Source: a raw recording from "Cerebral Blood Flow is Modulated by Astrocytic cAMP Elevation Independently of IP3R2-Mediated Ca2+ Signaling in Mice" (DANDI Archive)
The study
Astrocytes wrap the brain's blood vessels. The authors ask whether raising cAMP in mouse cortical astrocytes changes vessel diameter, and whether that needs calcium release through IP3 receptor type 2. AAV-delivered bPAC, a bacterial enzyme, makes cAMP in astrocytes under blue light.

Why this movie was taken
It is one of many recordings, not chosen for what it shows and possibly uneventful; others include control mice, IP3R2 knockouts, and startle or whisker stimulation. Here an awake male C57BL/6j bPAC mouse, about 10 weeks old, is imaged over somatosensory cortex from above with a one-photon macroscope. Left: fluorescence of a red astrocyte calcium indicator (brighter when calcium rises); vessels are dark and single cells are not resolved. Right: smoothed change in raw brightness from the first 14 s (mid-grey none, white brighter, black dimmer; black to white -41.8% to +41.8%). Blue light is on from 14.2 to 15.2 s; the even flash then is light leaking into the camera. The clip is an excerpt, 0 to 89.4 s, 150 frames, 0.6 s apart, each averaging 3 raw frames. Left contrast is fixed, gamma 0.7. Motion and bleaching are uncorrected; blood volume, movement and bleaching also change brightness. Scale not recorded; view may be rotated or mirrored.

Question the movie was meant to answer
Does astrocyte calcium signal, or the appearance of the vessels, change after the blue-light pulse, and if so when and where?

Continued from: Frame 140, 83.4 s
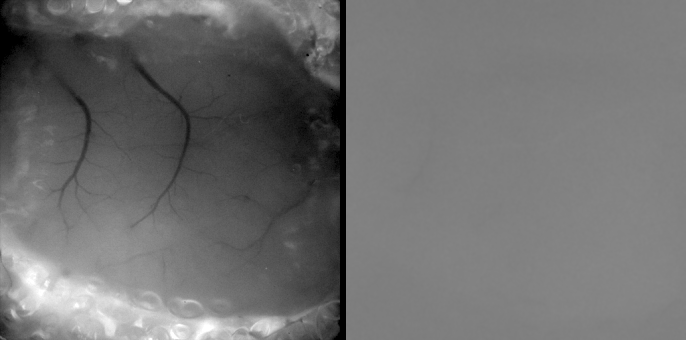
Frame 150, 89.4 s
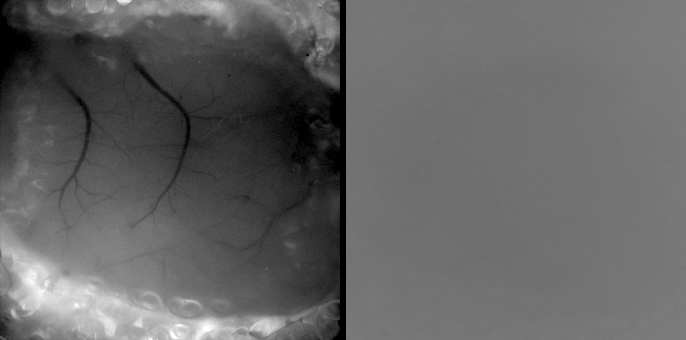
The cortex finishes its undershoot after the 81.6 s crest and ends about a twentieth below its pre-light level. The pooled astrocyte signal drops to almost this depth at 84.6 s, returns to about baseline at 86.4 s, then slips back to its lowest level of the clip by 89.4 s, across the whole cortex and without a focus or front. Both trunks turn faintly light at 86.4 s, as fine crossing vessels blur, and lose this as the tissue dims again. A brief fall in blood or deoxyhaemoglobin explains this better than calcium, though movement or defocus could add. Bleaching may contribute to the final deficit.

Over the clip, the only gain well above the recurring fluctuations came during and just after the light pulse, strongest around the lower trunk branches. Leaked light explains part of it only until the pulse ended. A control mouse given the same pulse keeps no gain beyond that, so the later part here is most likely astrocyte calcium that depends on bPAC, with blood shaping its decay. Thin vessels darkened briefly as it faded, but no lasting change in trunk width followed, and smaller calibre changes would be missed here.

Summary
Astrocytes wrap cortical vessels, and their calcium can influence vascular muscle. Here blue light should make bPAC produce cAMP directly, possibly leading to calcium release through IP3R2; the movie shows neither step directly. Before the pulse, the pooled astrocyte signal fluctuated by only a few percent. The whole window brightened at 14.4 s. The exposed cortex then kept gaining as the light ended, reaching about 45% above baseline around the lower trunk branches at 16.2 s, while the rim beyond the window edge dimmed at light-off. The signal fell fast to roughly a fifth above baseline by 18.0 s, when thin vessels briefly darkened, then unevenly to a twentieth by 24.0 s. Widespread swells crested near 30 and 40 s, at roughly a tenth to a seventh above baseline, before the signal returned to baseline by about 48 s. Smaller swells crested near 54, 71 and 79 to 82 s, and the clip ended about a twentieth below baseline. The trunks alternated faintly between lighter and darker, probably from changing blood content, oxygenation or small movements. Their width stayed within about 6% of baseline throughout.

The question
The movie largely answers this. The indicator signal rises from 14.4 s, peaks at 16.2 s across the cortex, most strongly around the lower trunk branches, halves in about two seconds and mostly decays by 20 to 24 s. Leaked light explains only part of the first second. After light-off, a control mouse given the same pulse is back at its pre-light level by 15.6 s, while this mouse and the other bPAC recordings examined stay well above it, so the later gain is most likely astrocyte calcium that depends on bPAC. One control animal, unknown indicator expression and blood absorption limit that conclusion. Crests near 30 and 40 s could include delayed calcium, but swings of similar size occur in the control mouse. Thin, possibly arterial, vessels darken at about 17 to 18.6 s, as if briefly holding more blood. Comparing 0.0 with 89.4 s shows no lasting trunk width change. Small calibre changes would be missed, and one mouse cannot test dependence on IP3R2.

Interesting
1. The swells near 30 and 40 s exceed anything in this movie's 14 s baseline. Light or cAMP may have increased arousal, vasomotion or astrocyte excitability; equally, the baseline may be too short. Spontaneous activity is favoured, because the control mouse swings by a similar amount before any light, and another recording of this mouse shows smaller late swells. Confidence is low to moderate. Longer baselines, pupil and locomotion tracking, and more mice without bPAC would test this.

2. Thin vessels darken most at 18.0 s, about two seconds after the calcium peak, while the tissue is already dimming; two other recordings of this mouse show a similar lag in the long lower vessel. A short pulse of arterial blood would fit, and confidence is moderate because focus can also sharpen vessels. Trunks also often lighten as the cortex brightens, then darken as it dims (42 to 43, 52 to 55 and 82 s), so blood probably shapes part of the pooled signal. Two-photon vessel diameter, reflectance at haemoglobin-sensitive wavelengths, or a calcium-insensitive red protein would separate these.

3. The gain around light-off is strongest around the lower trunk branches, and the pattern recurs in a second recording of this mouse. Astrocytes there may express more bPAC or indicator, or respond more strongly. This region is also brighter at rest, so fixed background glow would dilute its percentage change less, and uneven light could add. The pattern is clear; its cause is not. Mapping bPAC and indicator expression, subtracting background and moving the light would distinguish these.

